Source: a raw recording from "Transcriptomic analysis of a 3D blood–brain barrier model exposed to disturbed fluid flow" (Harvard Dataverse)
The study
The authors build a bifurcating vessel lined with human brain endothelial cells (hCMEC/D3), surrounded by smooth muscle cells and astrocytes in a collagen-based hydrogel. They expose it to flow for 24 h and ask how disturbed and fully developed flow affect the endothelium, and what the proteoglycan lumican does for its barrier.

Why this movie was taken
It is one of a set of permeability time-lapses, one per stage position, of vessels with endothelial lumican knockdown, with or without lumican added to the gel. From its file name, this one is siRNA knockdown, apparently without added lumican; position 3 of 4. The assay is inferred: after the 24 h of flow, 4 kDa FITC-dextran is perfused at 10 µL/min. Grey is widefield dextran fluorescence, including out-of-focus light; cells are unlabelled. 21 frames about 30 s apart, 0–612 s; 4.88 µm per pixel, field 3.3 mm. The delay from dye start to the first frame, flow region and flow direction are unknown; structures are not labelled. Contrast is fixed within the movie, gamma 0.8. Frames are unregistered, so whole-field shifts are likely device or stage movement. No scrambled-control movie is identified.

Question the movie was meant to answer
Does tracer fluorescence outside the vessel lumen change during perfusion, and if so, where and how fast?

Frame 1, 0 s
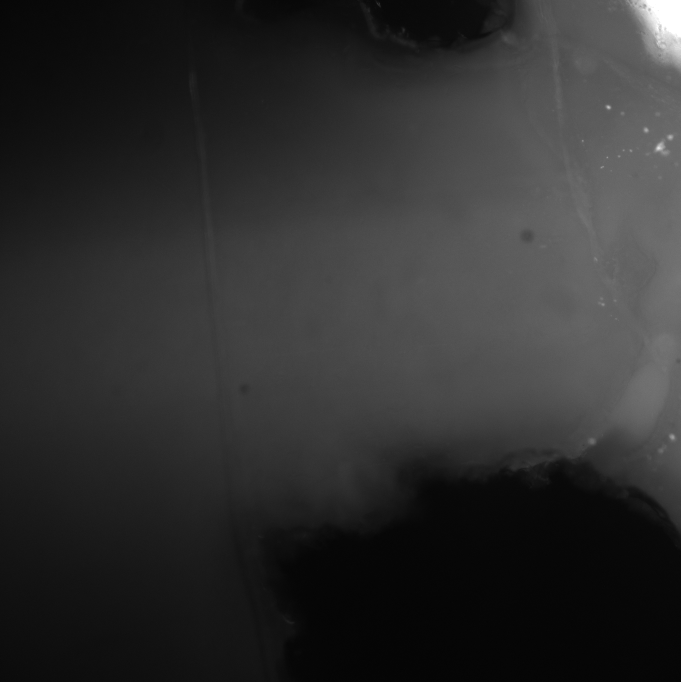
The system is an engineered brain vessel. hCMEC/D3 endothelial cells line a channel through collagen-based gel that holds smooth muscle cells and astrocytes. In brain endothelium, tight junctions seal the gaps between cells and vesicle traffic is low, so even a small inert sugar such as 4 kDa dextran should cross slowly. Here the endothelium has been depleted of lumican, a collagen-binding proteoglycan, apparently with none added back to the gel. The assay asks whether dextran escapes the lumen. If junctions are loose, dextran should pass between cells and spread diffusively, over roughly a few hundred micrometres in ten minutes if gel slows it only modestly.

Fluorescence is already widespread at this first frame: a broad, soft-edged band crosses the field, fading away from a saturated corner. This is therefore not a dye-free baseline, and earlier leakage cannot be separated from lumen dye blurred above and below focus. The band may be the dye-filled lumen, but its walls are not certain. A brighter oval pocket lies beside a large, ragged-edged dark region that holds little tracer, perhaps excluded gel, device material or air. Bright specks probably mark dextran held by debris or cells. Barrier function can be judged only from changes that follow.

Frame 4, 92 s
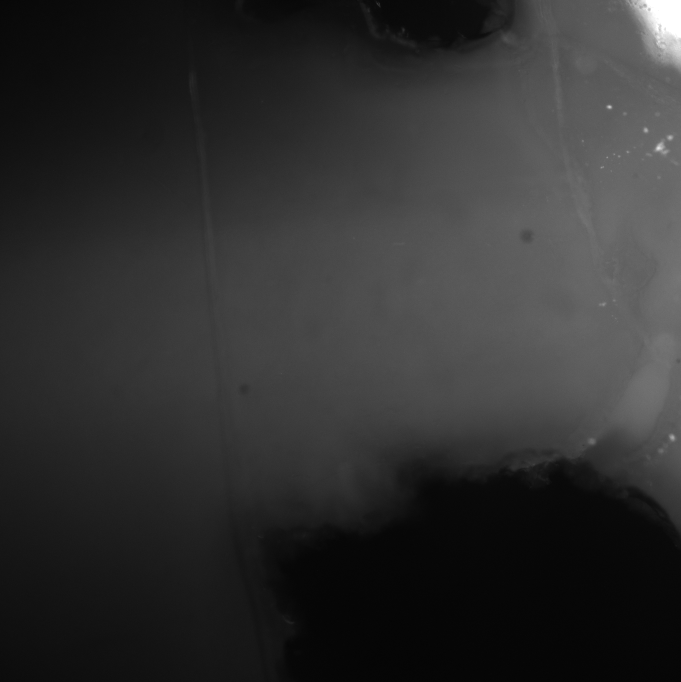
Dextran is already building up outside the lumen. Over these 92 s the dim gel flanking the band brightens on both sides, by about 6–7% close to the band and 12–13% farther out, while the band itself gains only about 2%. The rise is too faint and smooth to see as an advancing front, but it climbs frame after frame, and the points where the signal falls to half the band's brightness have moved outward by roughly 50–70 µm. If extra dye or lamp light were simply brightening the lumen, its blur would rise in the same small proportion, so tracer is probably entering the gel. Passage between lumican-depleted endothelial cells is the likely route, although bare patches or entry elsewhere along the gel could look the same. Diffusion allows it: 4 kDa dextran moves at about 135 µm²/s in solution and only slightly slower in collagen gel (PMC3842966), or some 150 µm in this time.

The pocket beside the dark region is unchanged; its waist and the rounded area next to it were already joined at the start.

Some specks have shifted relative to their neighbours, so they are loose particles rather than fixed cells. A faint short streak along the band hints at moving fluid, weakly supporting its identity as perfused lumen.

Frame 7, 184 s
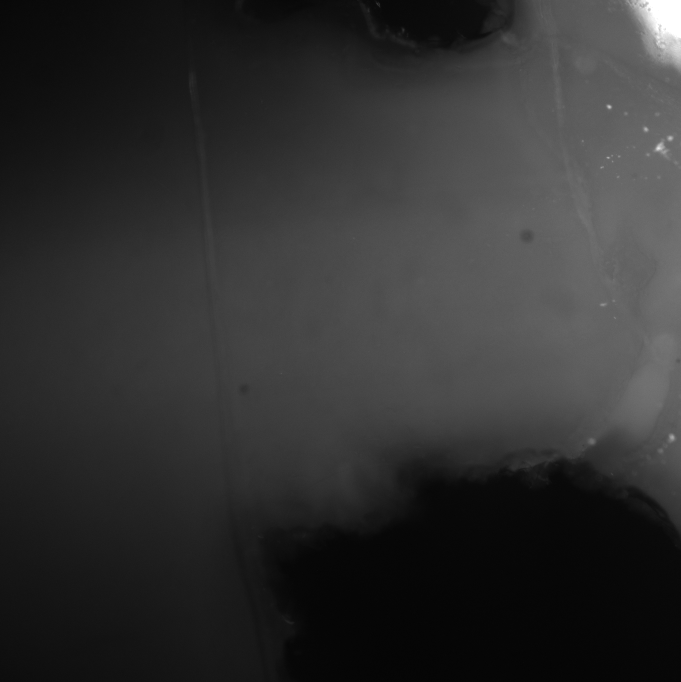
Dextran keeps accumulating in the gel at about the same pace. By 184 s the nearer flanks are roughly 11–13% brighter than at the start and the farther gel about 22%, against 2–3% for the band. The half-brightness points now lie about 80 µm farther out on one side and 130 µm on the side of the large dark region. A tight barrier would leave the flanks nearly flat; a steady climb fits continuous entry of tracer that then spreads by diffusion. hCMEC/D3 layers are only moderately restrictive even when normal, probably because claudin-5 is low (PMC7449095), so this cannot be put down to lumican loss from one vessel. The large dark region hardly gains, which argues against a drifting lamp or camera offset, and confirms that almost no tracer enters it.

The band's steepest edge stays in place even as the gel beyond it fills. That is what a fixed vessel wall with tracer collecting outside it should look like.

The pocket beside the dark region keeps its size, waist and outline, so it is not where the change is happening.

Another faint streak appeared along the band at 122 s and was gone by 184 s. This fits particles carried by flow and modestly strengthens the band's identity as perfused lumen.

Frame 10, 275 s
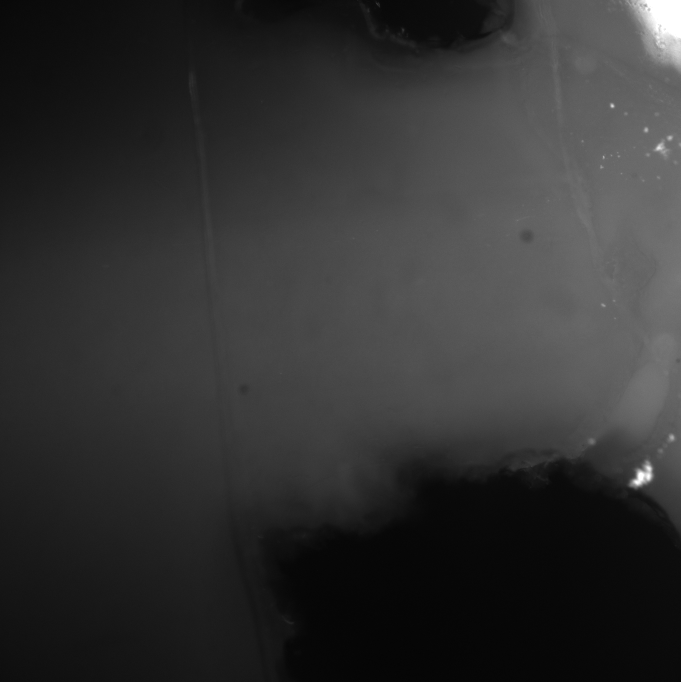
Tracer entry into the gel has not slowed: by 275 s the farther gel is about a third brighter than at the start and the nearer flanks 17–18%, while the band has gained 3–4%. Diffusion could carry dextran about 270 µm in this time. The half-brightness points have moved outward by 120–210 µm, so a permeable wall feeding gel by diffusion is enough to explain the spread.

The new event is the arrival of a lobed, very bright clump, about 160 by 90 µm, at the rim of the dark region below the pocket. It is absent at 245 s and present at 275 s, and no diffuse halo surrounds it, so it looks like a delivered solid body and not tracer crossing a barrier. The gel's slow brightening began well before it came, so it is not the source. It is probably an aggregate of debris or shed cells that has taken up or bound dextran; unlabelled, it cannot be identified as endothelium. A body this large could not pass through intact collagen mesh, so fluid probably moves through an open space here, or above or below the gel. It is not streaked, so it was slow or lodged during the exposure.

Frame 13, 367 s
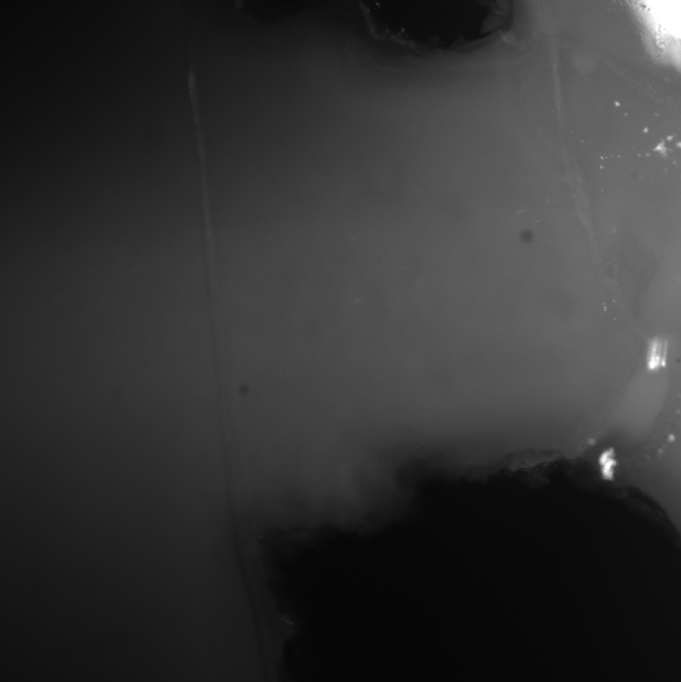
The gel outside the lumen goes on filling with dextran: by 367 s its farther parts are some 42–45% brighter than at the start and the nearer flanks 21–24%, against 4–5% in the band. The band's steepest edge stays put while the step across it grows shallower, as expected when tracer collects just outside a fixed vessel wall.

Separately, fluid moves solid bodies through an open space beside the gel. By 306 s the bright clump had turned and shifted about 170 µm along the rim of the dark region, and it then barely moved through 367 s, so it has probably lodged there.

At 367 s a second bright body appears at the waist between the pocket and the rounded area, smeared along its direction of travel. It was moving quickly during the exposure, although one smear cannot say which way along that line. Motion there suggests the pocket belongs to a flow path, perhaps the lumen itself. A path above or below it remains possible. These bodies are probably debris or shed cells carrying dextran, so their brightness should not count as permeability. Faint streaks also reappear in the band, consistent with flow there too.

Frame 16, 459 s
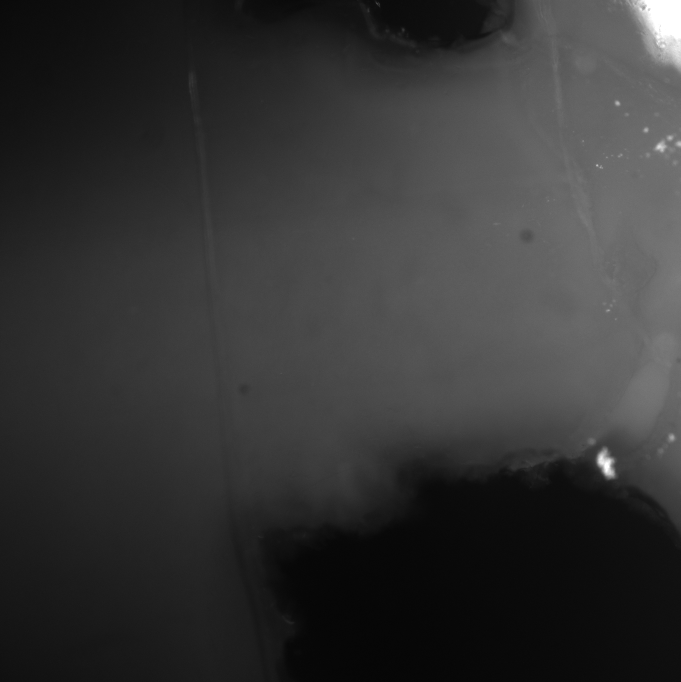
Dextran keeps crossing into the gel without a plateau. By 459 s the farther gel is about 53–57% brighter than at the start and the nearer flanks 26–30%, with the band up only 5–6%. Half-brightness points have moved outward by about 200 µm on one side and 360 µm on the other. Diffusion alone could carry dextran roughly 350 µm in this time, so no bulk flow into the gel is needed.

Loose bodies are still being carried through fluid-filled space. The smeared body has left the waist by 398 s, when one lies sharply resolved at the pocket's lower end, about 430 µm away. At 428 s one sits outside the pocket, nearly 900 µm from there, and by 459 s none is left. With 30 s gaps, these could be one body changing course or several. The pocket's outline is unchanged and they leave no dextran trail, which fits debris or cell aggregates more than leakage.

The 428 s position corrects my stronger reading of the pocket as the flow path: bodies are not confined to it, so they may travel in a broader space above or below. The lodged clump pivots by about 20° but stays put, apparently snagged while fluid tugs at it.

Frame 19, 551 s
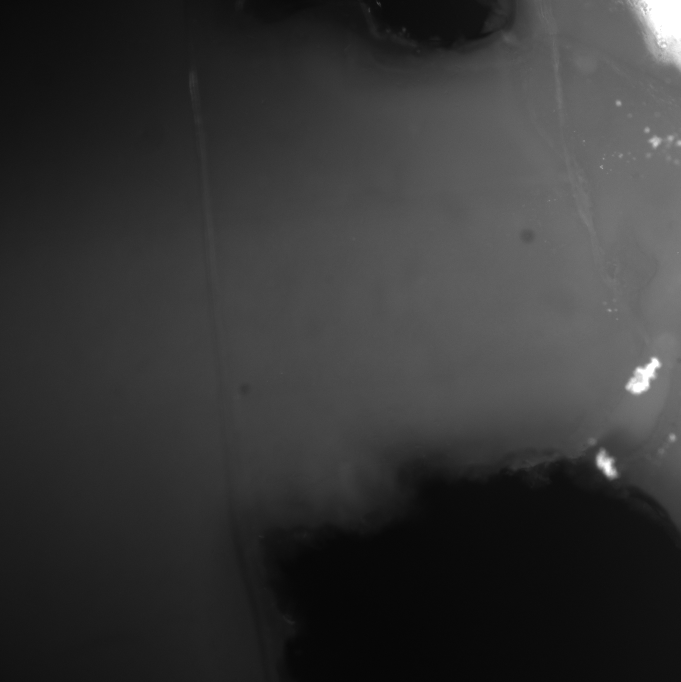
The gel is still gaining dextran: by 551 s its farther parts are about 63–70% brighter than at the start and the nearer flanks 31–35%, against 6–8% in the band. A small extra lift at 490–520 s that also reaches the excluded dark region and then fades is probably stray light; the flank rise continues beneath it.

Fluid has also delivered another solid body. A ragged clump about 225 by 110 µm, absent at 490 s, lies over the pocket at 520 s and has barely moved by 551 s. Unlike the earlier fast-moving bodies it has stopped, probably caught on a surface, while the rim clump stays lodged and goes on pivoting. Both are far brighter than the dye around them, so they probably bind dextran or are undissolved tracer or autofluorescent debris. If they were shed endothelium, bare matrix would be one route for the tracer now filling the gel. But the filling is broad, lies on both sides of the band and began before any clump appeared, which fits a generally permeable wall better than one fresh bare patch.

The clump covers part of the pocket and its waist. The pocket's visible edges keep their place, so there is no sign that its walls yield.

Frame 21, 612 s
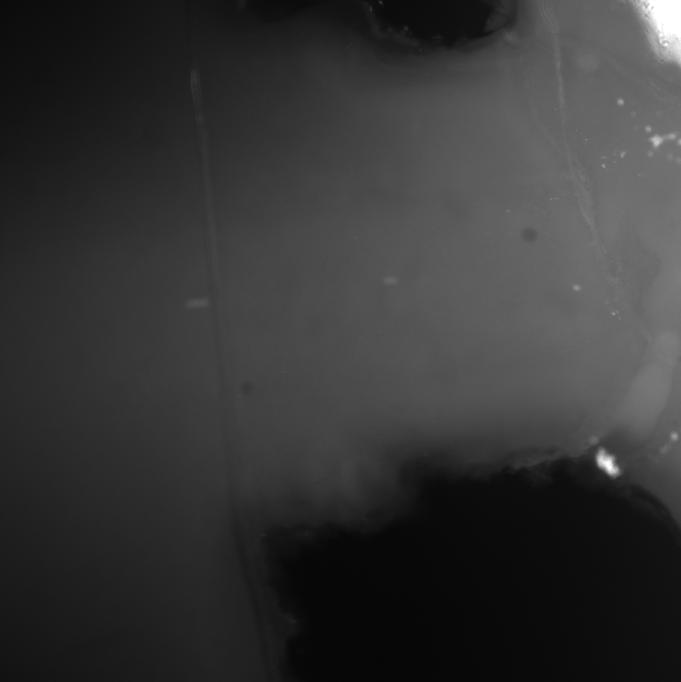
The recording ends with dextran still accumulating outside the lumen. At 612 s the farther gel is about 70–80% brighter than at the start and the nearer flanks about 35%, while the band has gained only 7–8%. The half-brightness points have moved outward by some 250 µm on one side and about 500 µm on the side of the large dark region. The 500 µm is a shift in brightness, not a distance dye travelled from the wall. Tracer is therefore probably crossing the wall continuously, though without a dye-free baseline or control lumican's share is unknown.

Flow has also freed the stalled clump. By 581 s the clump over the pocket is gone, and a curved smear, probably the same body, lies over 400 µm away beyond the rounded area; by 612 s it has left the field. My earlier "caught on a surface" was only a pause. The curve fits turning flow or a tumbling body, but one exposure cannot establish a recirculating eddy. The pocket, uncovered, has the same outline as before.

At 612 s three particles lie in the band, two streaked along its length, the longest just beyond the thin line crossing it. Fluid therefore moves on both sides of that line, which is probably not a closed wall.

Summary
The system is a gel-embedded vessel whose lumican-depleted brain endothelium should slow the escape of 4 kDa dextran. Dextran was already widespread at 0 s, in a broad band that is probably perfused lumen. From then to 612 s the gel on both sides of the band brightened steadily, with no plateau, while the band gained only 7–8%. The band's upper edge stayed in place to 459 s as the step across it flattened, as expected for a fixed wall with tracer collecting outside it. The change is smooth and slow, so it is hard to see by eye.

Solid bodies also travelled in moving fluid. A bright clump reached the dark region's rim by 275 s, shifted by 306 s, then stayed lodged, pivoting by nearly 50°. A smeared body appeared at the pocket's waist at 367 s, with others (or the same one) at 398 and 428 s. A larger clump paused over the pocket at 520–551 s, moved off by 581 s and was gone by 612 s. The pocket itself did not change. Particle streaks in the band, clearest at 612 s, support flow there.

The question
Yes, tracer fluorescence outside the probable lumen rises throughout. Relative to 0 s, the farther gel is up about 12% at 92 s, 33% at 275 s, 55% at 459 s and 70–80% at 612 s; gel nearer the band ends about 35% up. The half-brightness points move outward by about 250 µm on one side and 500 µm on the other. A brighter lamp or lumen would have raised band and flanks in proportion, and the excluded dark region gained under one brightness unit, against 5–12 in the flanks, so tracer entering the gel is the best reading. The bright bodies at 275–581 s are delivered solids and should not count.

The route is not shown: leakage between cells, bare patches and entry elsewhere along the gel all remain possible. Treating the band as a cylindrical lumen gives a crude permeability of a few 10⁻⁵ cm/s, similar to 1.5 × 10⁻⁵ cm/s for 10 kDa dextran in another hCMEC/D3 device (PMC6584314); widefield blur and an uncertain wall make this an order of magnitude only. The same flank-over-lumen rise occurs at this vessel's other three positions. Of two knockdown vessels probably given lumican in the gel, one position also shows it and one shows little. Without a scrambled control, lumican's effect cannot be judged.

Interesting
1. Bodies over 100 µm long, far brighter than nearby dye, travel through the device (275–581 s). They could be shed endothelial sheets, gel fragments or dextran aggregates. I am confident they are mobile solids, but not of their identity. Collecting the outflow and staining for nuclei, CD31 and collagen, alongside dye-only and control vessels, would tell, as would staining the vessel for bare patches.

2. Dextran gain is uneven (0–490 s): largest in the gel between the band and the smaller dark region, toward the bright corner. The wall may leak more there, perhaps where flow differs, or the gel may simply be deeper or fed from the bright region. I am confident of the pattern, not the cause. Confocal imaging of the same stretch from before dye entry, followed by claudin-5 and VE-cadherin staining, would test it.

3. Specks beside the thin line nearest the pocket rearrange over minutes yet stay clustered, while band particles streak at 612 s. This suggests sheltered, slow fluid or loose tethering close to faster flow, which could expose endothelium to different shear. Confidence is moderate for the contrast, low for the cause. Fast bead tracking at several depths, then junction staining, would test it.

